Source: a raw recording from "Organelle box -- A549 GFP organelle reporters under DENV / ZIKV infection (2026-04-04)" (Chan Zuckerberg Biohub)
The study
Live human lung adenocarcinoma A549 cells, each well carrying one GFP-tagged organelle marker, were filmed in 3D on a spinning-disk confocal as uninfected controls or after adding Dengue or Zika virus. For this marker there are two wells and 18 fields per condition.

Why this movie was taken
It is one field among many in a survey of organelles during infection, not chosen for what it shows, and may be uneventful. Dengue condition, well B5. Left: GFP-tagged GOLGA2, marking the Golgi apparatus, as a maximum projection that may miss part of the cells' depth (gamma 0.7, brightest parts can saturate). Right: label-free phase, one plane, reconstructed from brightfield. Five frames at 0, 6, 12, 18 and 24 h after the first; filming began a few hours after virus was added, dose not given. Scale 0.352 µm per pixel. No channel shows which cells are infected. Cells can move, divide or detach unseen between frames. Contrast is fixed; bleaching, drift and focus are uncorrected. Machine-predicted nucleus and membrane channels are not shown.

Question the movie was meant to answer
In a well given Dengue virus, do the Golgi marker's brightness and arrangement, or the cells' number and appearance, change over 24 h, and does any change differ from uninfected wells?

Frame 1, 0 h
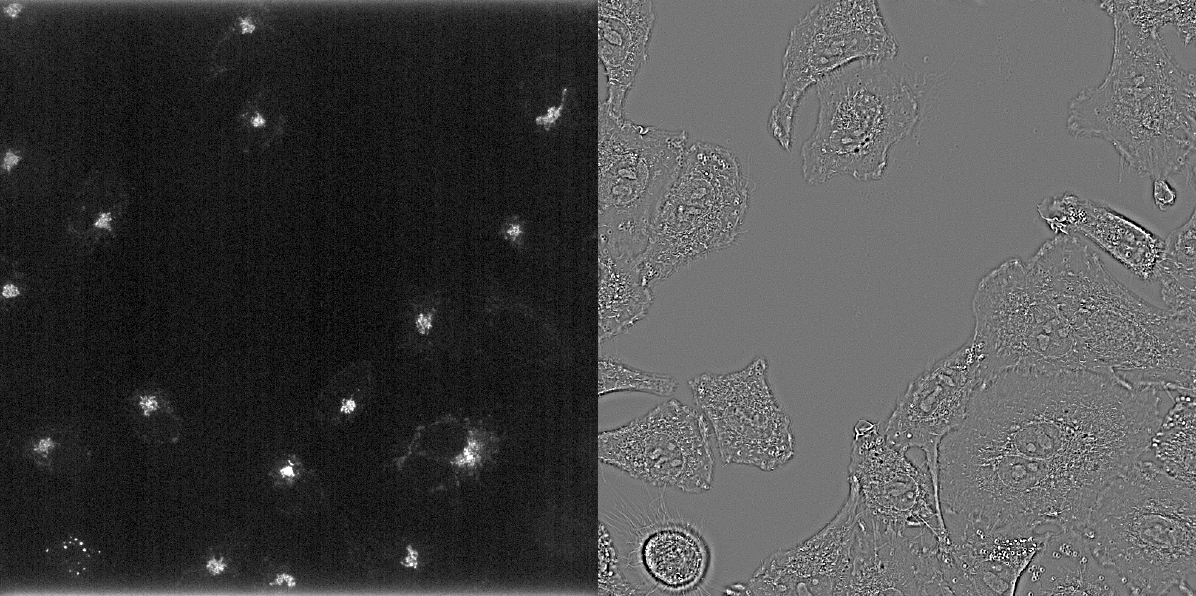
These A549 cells, epithelial cells from a lung carcinoma, each carry GFP on GOLGA2 (GM130), a matrix protein on the cis face of the Golgi. GOLGA2 helps tether vesicles arriving from the ER and link stacks into a ribbon, which dynein and microtubules hold near the centrosome. Dengue depends on this route: in other work, its RNA replicates on remodelled ER membranes, new particles bud into the ER, and furin matures them in the trans-Golgi as they leave. The experiment asks whether that load alters the Golgi or the cells over a day.

At this first time point, a few hours after virus was added, most Golgi look intact. Most spread cells keep one compact, granular juxtanuclear cluster, and the well-spread cells show no obvious damage. A few flat cells in the right-hand sheet show only a faint, diffuse haze or ring of GOLGA2; they probably express little marker, since uninfected wells contain such cells too. The very large, flat cell holds two nuclei side by side, each with its own nucleoli. Its Golgi is bigger, with faint strands reaching around both nuclei, probably scaling with cell size and ploidy. The rounded cell is the other exception: its GOLGA2 is split into scattered puncta. That fits mitosis, when CDK1 phosphorylates GOLGA2 and the ribbon disassembles (PMC6754406), though no chromosomes are visible to confirm it and a dying cell could look similar. Cells sit in loose islands with open substrate between them, leaving room to migrate and divide. Infection cannot be read from this frame.

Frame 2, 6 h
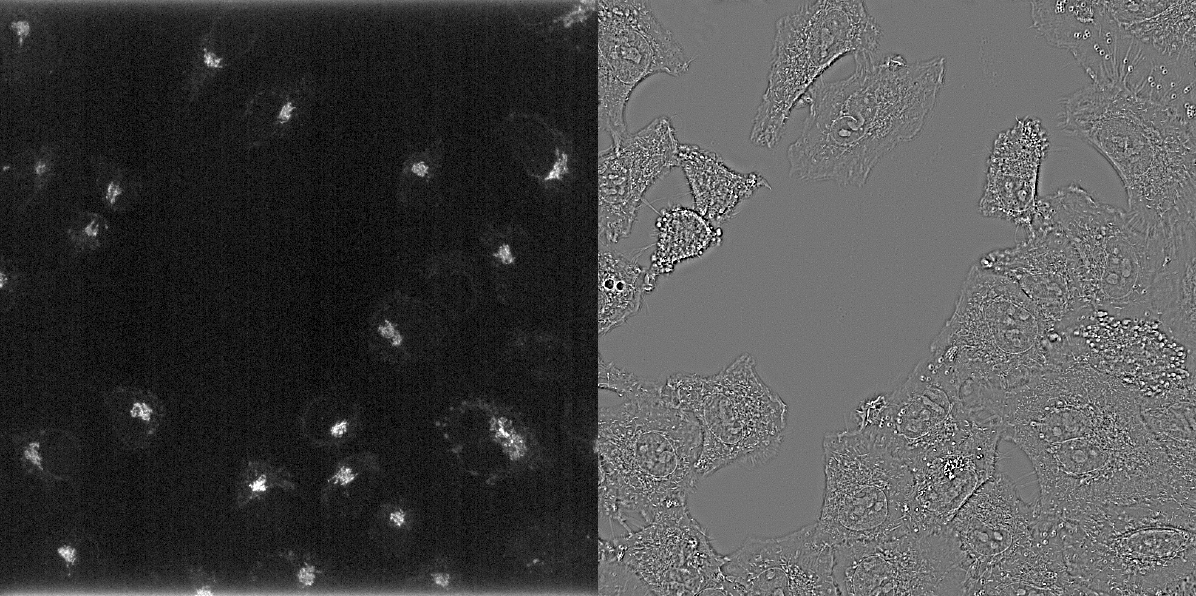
Over these six hours the cells keep growing and moving, and most hold their Golgi together. About 18 Golgi become about 23, through division, migration or both. In the left island, where one broad cell had one Golgi, two smaller cells now sit side by side, each with its own cluster, so they are probably daughters that each rebuilt a Golgi. The rounded cell with scattered GOLGA2 is gone, and a spread cell in its place has a compact Golgi. This favours mitosis over death, but only one candidate daughter is in view; the other may lie beyond the nearby field edge.

The giant cell shows a further change: its main cluster is longer and more open, and the strands around its two nuclei now look more like separate puncta. Ribbon remodelling or a new cell orientation could explain this; infection could too, but nothing identifies it.

In the right-hand sheet, one cell is now packed with vesicles and has only faint, diffuse GOLGA2. A flat cell in the same place at 0 h already had weak GOLGA2, so low marker expression, rather than Golgi loss as the vesicles formed, is the likelier reading, if it is the same cell. What filled it with vesicles is unknown. There is no field-wide Golgi breakdown or cell loss.

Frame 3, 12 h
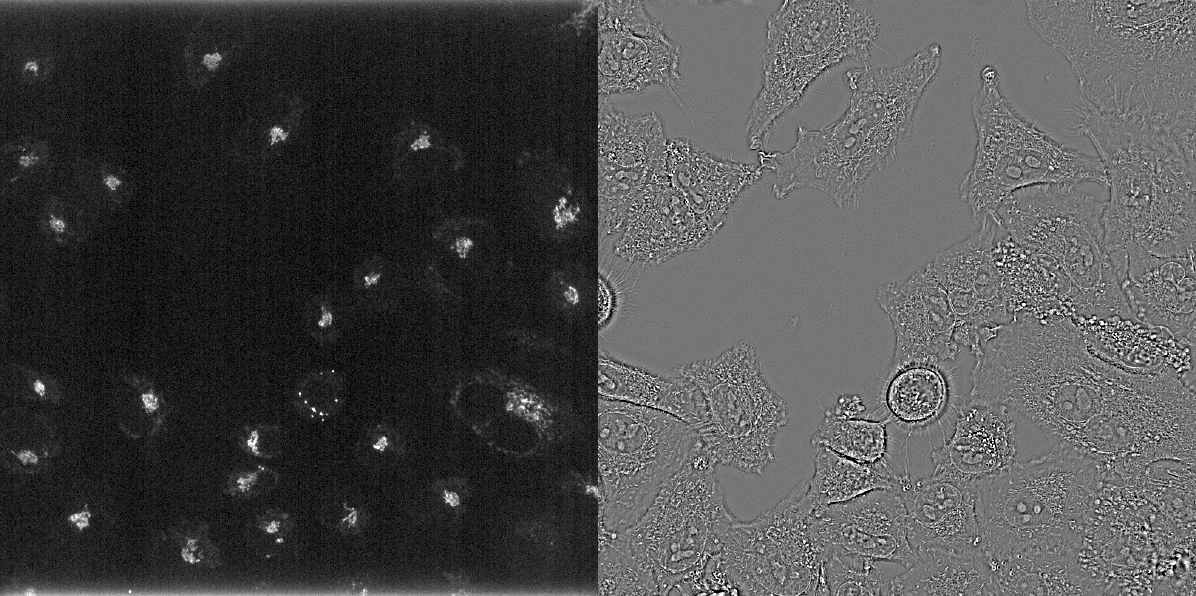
The population is still cycling, and mitosis explains the most striking Golgi change. In the central island a cell has rounded up on retraction fibres, and its GOLGA2 is reduced to bright puncta over a faint haze. A clean outline without blebs favours mitotic Golgi disassembly over death, though chromosomes are not visible. A second cell on retraction fibres is rounded up at the left edge, only partly in view. Beside the central rounded cell, two small cells share a sharp border and each has its own Golgi, one with stray puncta nearby; they are probably recent daughters finishing reassembly. The two presumed daughters from 6 h have spread out and kept compact clusters, which supports that reading. Golgi number edges up to the mid-twenties, and most remain one or two closely joined pieces.

The giant cell's main Golgi is broader and looser, but its perinuclear strands look more continuous again, so the puncta noted at 6 h were not progressive fragmentation. The strands now outline its two nuclei as two dark areas. Vesicle-packed material now lies in two neighbouring places in the right-hand sheet: a narrow, attached cell weak in GOLGA2 and a clump beside it. Nothing here points specifically to infection.

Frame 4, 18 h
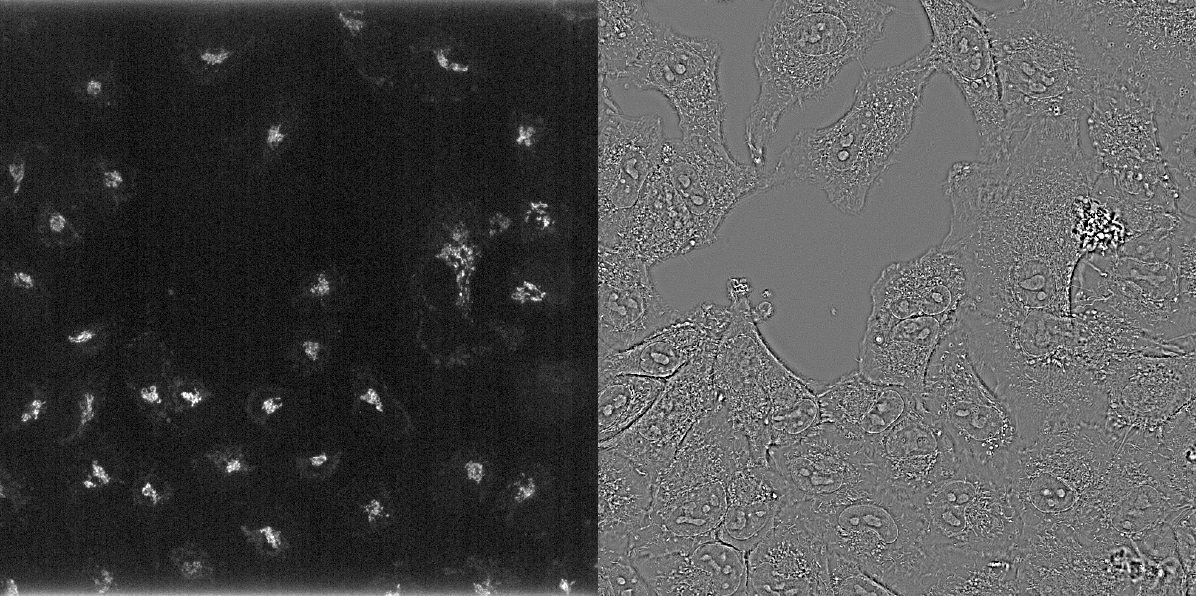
The Golgi ribbon begins to loosen in many ordinary cells. About four in ten now show GOLGA2 split into three or more bright pieces, against fewer than two in ten at 12 h, although nearly all of these pieces still cluster beside the nucleus. Weaker links between stacks would produce this. Infection is possible, but cell-cycle stage, stress and crowding could contribute. It is not a Golgi collapse.

Growth and migration are closing the gaps: the islands now join around a smaller patch of bare substrate, and the Golgi count rises from the mid-twenties to the mid-thirties. The rounded cell has disappeared, and its site is filled with spread, nucleated cells that each hold a juxtanuclear Golgi. This again favours completed mitosis and ribbon reassembly, although the daughters cannot be singled out.

One cell has probably died. A shrunken, coarsely blebbed body about 18 µm across, with weak GOLGA2, now sits at the edge of the giant cell, close to where vesicle-packed cells lay at 12 h. It may be one of them, but the link was not filmed, and a single death does not implicate Dengue.

The giant cell appears to have moved about 40 µm, and its GOLGA2 is drawn into a long column of separate elements along a thick fold beside its two nuclei. Stretching as the cell repositions could explain this, as could looser ribbon linkage.

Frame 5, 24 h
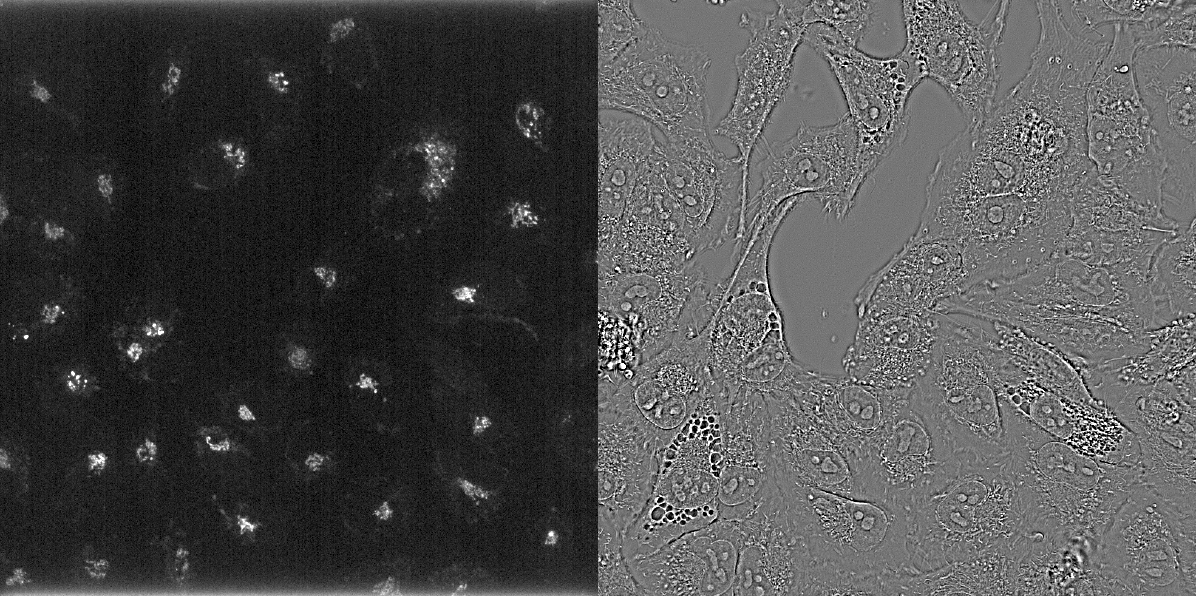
Large vacuoles now fill several cells, the clearest change of appearance in this movie. They crowd one cell in the lower-left sheet and line the edges of two cells bordering the gap; a fourth cell, on the right, has a few large vacuoles and is packed with smaller vesicles. Swollen endosomes, macropinosomes or dilated ER could produce this. In other work Zika causes ER-derived vacuolation (PMC6971992), but stress and crowding remain possible here. Golgi collapse does not accompany it: the heavily vacuolated cell still has a compact GOLGA2 cluster, while the two beside the gap have more beaded ones.

Beading of the Golgi has spread further. More than half of ordinary Golgi now show three or more bright pieces, though most remain juxtanuclear, and their GOLGA2 is slightly dimmer than at 0 h, which bleaching or focus could explain. In other cell lines Dengue and Zika expand the GOLGA2-marked Golgi at 48 h (PMC8648732); nothing here shows which cells are infected.

The giant cell's GOLGA2 column has become a broad crescent of fine puncta beside its two nuclei, consistent with looser ribbon linkage. A coarse granular patch now overlaps the top of this crescent. It is probably the blebbed body of 18 h, flattened against or engulfed by the giant cell, since both seem to have shifted together by about 40 µm. Another blebbed body lies at the left edge.

Golgi number stays in the mid-thirties, so growth has probably slowed or been offset by cell loss.

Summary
In these A549 cells, GOLGA2 helps tether vesicles and link Golgi stacks into a juxtanuclear ribbon, the route Dengue particles use to mature and leave in other work. Most cells kept a juxtanuclear Golgi throughout 24 h while the population grew and closed much of the open substrate. Golgi number rose from about 18 at 0 h to 23 at 6 h, the mid-twenties at 12 h and the mid-thirties at 18 h, then levelled off.

The ribbon loosened late: ordinary Golgi with three or more bright pieces rose from under 20% through 12 h to about 43% at 18 h and 55% at 24 h. Rounded cells at 0 and 12 h had GOLGA2 scattered into puncta; spread cells with juxtanuclear Golgi occupied those areas six hours later, which favours mitotic disassembly and rebuilding, though no division was filmed. One giant cell, with two nuclei from the start, loosened its large Golgi from a main cluster with strands to an open column at 18 h and a punctate crescent at 24 h. A blebbed, probably dying cell appeared beside it at 18 h and probably remained on or in it at 24 h, when another lay at the left edge. Large vacuoles filled several cells at 24 h.

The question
Within this field, yes: cell number rises to 18 h, Golgi become more beaded at 18 and 24 h, and vacuoles appear at 24 h. Brightness falls only slightly, by roughly 10 to 20% per Golgi depending on the measure, and bleaching, focus or projection depth could explain it. There is no general Golgi collapse or mass death.

Five other fields suggest what differs from uninfected wells. At 24 h, 55 to 57% of ordinary Golgi were in three or more pieces in all three Dengue fields examined (two wells), against 11 to 17% in three uninfected fields (two wells); at 0 h the two groups overlapped. Large vacuoles filled cells in all three Dengue fields and were not seen filling cells in the three uninfected ones. Golgi number levelled off after 18 h in the Dengue fields, a weaker contrast because starting density differed. Mean brightness fell in every Dengue field, but also in one or two uninfected fields, so it does not separate them clearly. With two wells per condition and no infection signal, this is a consistent association, not proof that Dengue caused it. The giant cell's loose Golgi is not specific: an uninfected field has similar cells.

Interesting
1. Late ribbon loosening without collapse. Golgi beading begins by 18 h, before large vacuoles are seen at 24 h. This could reflect the Golgi stress response reported in other flavivirus-infected cell lines (PMC8648732), or altered growth and crowding. The beading is clear in this field; the cause is unknown. Test by scoring all 18 fields per condition blind, with NS3 or envelope staining cell by cell and FRAP for ribbon connectivity.

2. Vacuolation that spares the cis-Golgi. At 24 h one cell is crowded with large vacuoles yet keeps a compact GOLGA2 cluster. Swelling of ER, endosomes or macropinosomes could do this. The vacuoles are clear; their origin is unknown. Test with ER and endosome markers, dextran uptake and viral staining.

3. A possible corpse engulfed by the giant cell. The blebbed body of 18 h seems to shift with the giant cell and lies flattened over its Golgi at 24 h. Uptake by a neighbour is a guess; it could simply be stuck on top. Test with frames every few minutes, 3D membrane imaging and a caspase reporter.

